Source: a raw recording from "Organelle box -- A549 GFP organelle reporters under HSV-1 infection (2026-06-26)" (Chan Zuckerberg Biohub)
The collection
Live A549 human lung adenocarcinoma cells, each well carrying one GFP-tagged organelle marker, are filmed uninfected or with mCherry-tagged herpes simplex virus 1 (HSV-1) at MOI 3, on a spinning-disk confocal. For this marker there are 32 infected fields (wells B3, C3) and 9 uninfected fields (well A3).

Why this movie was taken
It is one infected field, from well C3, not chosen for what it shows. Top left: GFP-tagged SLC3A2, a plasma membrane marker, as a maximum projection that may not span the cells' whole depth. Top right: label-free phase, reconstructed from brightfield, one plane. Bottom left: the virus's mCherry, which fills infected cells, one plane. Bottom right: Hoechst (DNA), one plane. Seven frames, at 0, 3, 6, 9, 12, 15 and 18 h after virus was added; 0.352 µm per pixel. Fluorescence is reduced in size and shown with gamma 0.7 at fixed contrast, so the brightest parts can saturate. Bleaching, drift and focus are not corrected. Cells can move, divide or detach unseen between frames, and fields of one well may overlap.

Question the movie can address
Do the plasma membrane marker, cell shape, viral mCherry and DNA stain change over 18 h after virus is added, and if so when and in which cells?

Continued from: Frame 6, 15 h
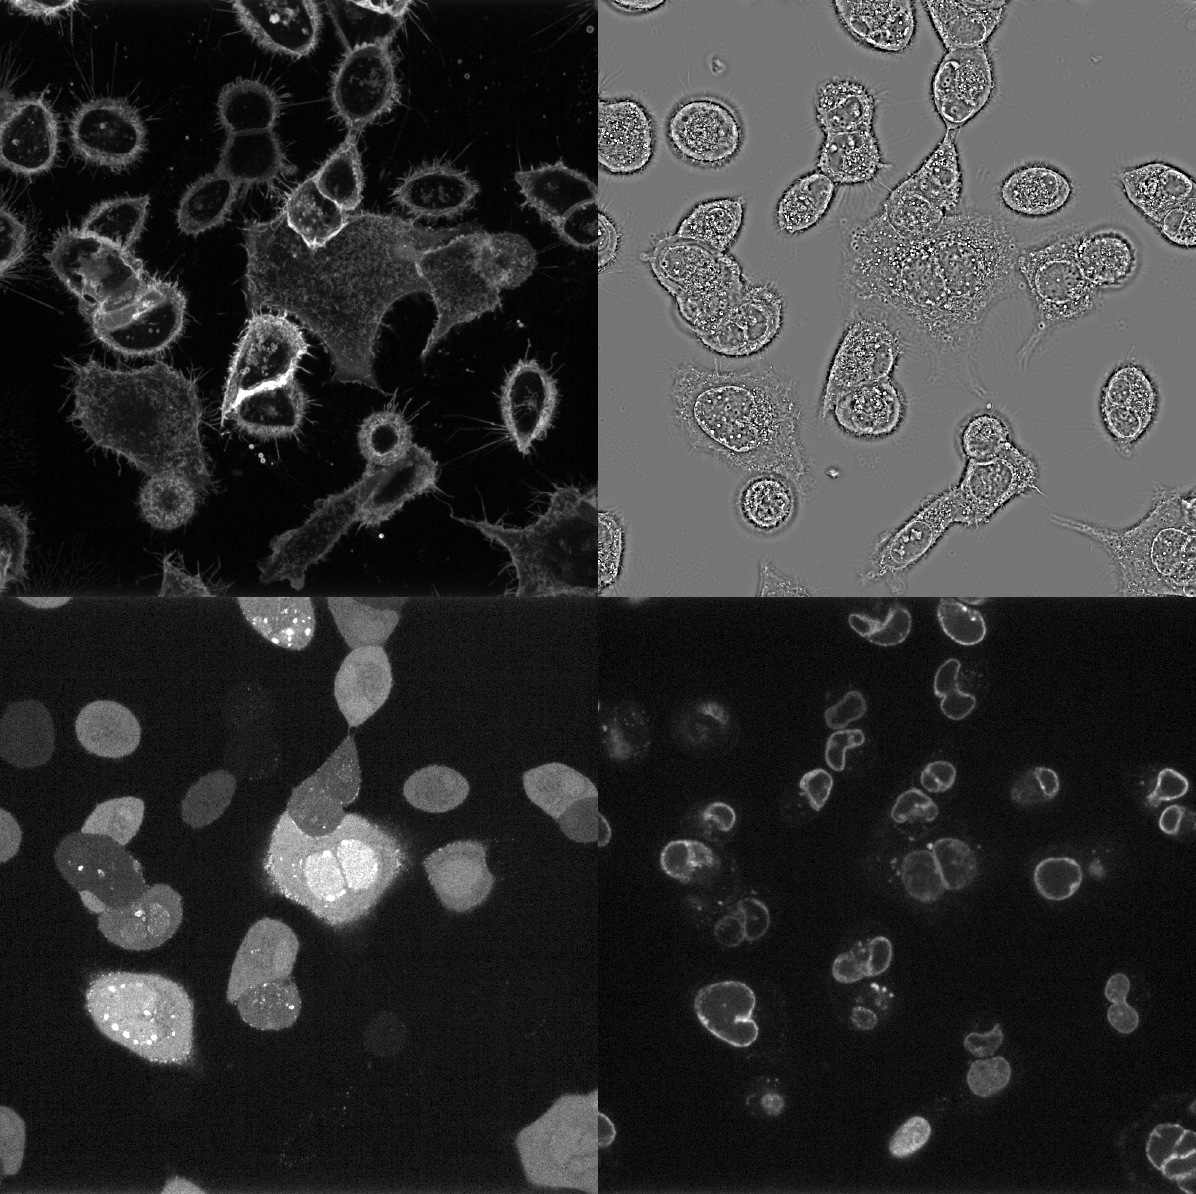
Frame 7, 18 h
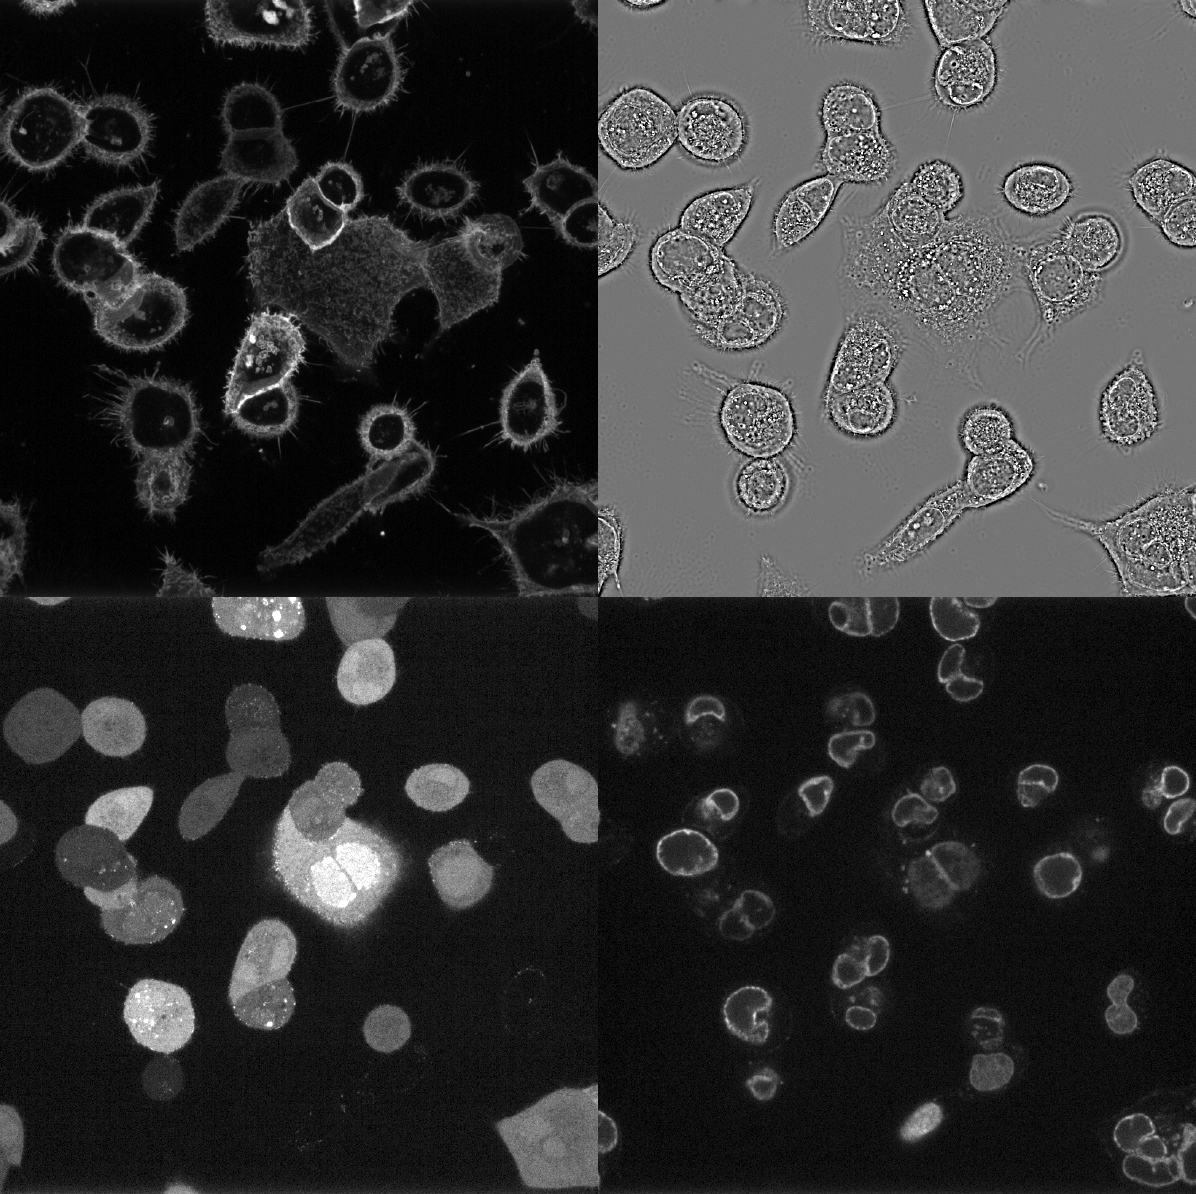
Infection is still spreading, and some infected cells are now losing their spread shape. The former spindle has rounded up, leaving SLC3A2-lined retraction fibres while its mCherry stays high. The upper chain cell and the small cell below it have also rounded, and the cell bridge between them has thinned to a fine SLC3A2-lined thread. Weakened adhesion or cytoskeletal collapse late in infection probably contributes, but the binucleate cell stays broad as its nuclear mCherry rises further.

The upper dim pair and the lower group's small round cell are now clearly positive, confirming that their rim-stained nuclei and faint reporter at 15 h marked real infection. The lower group's two neighbours, the bilobed cell and the rounded cell beside the flat polygon remain without filling reporter; specks along their outlines could be attached virus or debris.

The clump-bearing cell now shows dim mCherry and a small rim-stained nucleus, so it is probably a live cell infected late.

SLC3A2 still outlines infected cells, but much less brightly. Over the still-flat binucleate cell it has fallen to about a quarter of its 0 h level, while uninfected fields stay about as bright as they began. Bleaching on this schedule is thus an unlikely main cause; reduced host synthesis, internalization or shedding could contribute. Some cells without reporter have dimmed too.

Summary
HSV-1 is known to deliver its genome to the nucleus, express viral genes and build replication compartments that displace host chromatin. Here, spread A549 cells (0 h) pulled in their edges by 3 h, when viral mCherry was only just detectable in two touching cells. By 6 h about seven cells expressed it, and most of these had Hoechst-stained DNA pushed to the nuclear rim, probably by replication compartments. Neighbours followed from 9 to 18 h, through late entry, slow infection or spread; the film cannot say which. Some late cells had rearranged their DNA while mCherry was still faint.

Shapes diverged. The binucleate cell narrowed, respread by 9 h and stayed broad, while the early spindle flattened by 12–15 h and rounded by 18 h. SLC3A2 still outlined infected cells at 18 h but had dimmed markedly, with internal spots in several cells. Two cells of the lower group, the bilobed cell and one rounded cell stayed without filling mCherry. The small clump-bearing cell, which blebbed and then became smooth, was dimly positive at 18 h.

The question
The movie answers much of it when set beside uninfected fields. Viral mCherry is faint at 3 h, clear by 6 h in early expressers and present around about 90% of nuclei by 18 h. DNA moves to the rim, by 6 h in early cells and by 15 h in the upper dim pair and the lower group's small round cell; three uninfected fields show no nuclei so strongly rim-stained. SLC3A2-lined area falls from about 83% to 34% of the field, in positive and negative cells, whereas the uninfected fields spread from about 60% to near confluence. A field from another infected well also lost about half its covered area, so retraction goes with infected wells, though not with reporter cell by cell. Nuclei in view stay near 32–33 here but nearly double in the uninfected fields, where mitoses are seen. Surface SLC3A2 dims: the flat binucleate cell falls to about a quarter of its starting level while uninfected fields hold theirs. Bleaching alone is unlikely, but focus, projection depth and cell thickness still limit it as a measure of amount.

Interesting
1. Chromatin displacement can be advanced while reporter is faint (upper chain cell, 9 then 12 h). In other work chromatin marginalization accompanies replication-compartment growth (PMC6832731). Here the delay may only reflect mCherry's promoter and maturation, and at 3 h intervals the two usually appear together. Moderate confidence. Test: image more often with labelled ICP8, and add a viral DNA polymerase inhibitor.

2. At least four cells stay without filling reporter at 18 h despite MOI 3, most of them with mCherry specks along their outlines. They could have missed entry, blocked it or silenced the genome; abortive infection is known in fibroblasts that very likely all met virus (PMC6570482). Low confidence; the specks may be debris. Test: stain capsids, viral genomes and ICP4, and follow longer.

3. SLC3A2 fades from the surface as internal spots appear in several infected cells. Host shutoff, internalization or shedding could explain the fading; spots may be endocytosed marker. Fairly sure of the fading, least sure of the cause: reporter-negative cells also dim, one has spots, and some spots predate mCherry. Test: full-depth stacks, surface-antibody uptake and endosome markers, compared with uninfected wells.

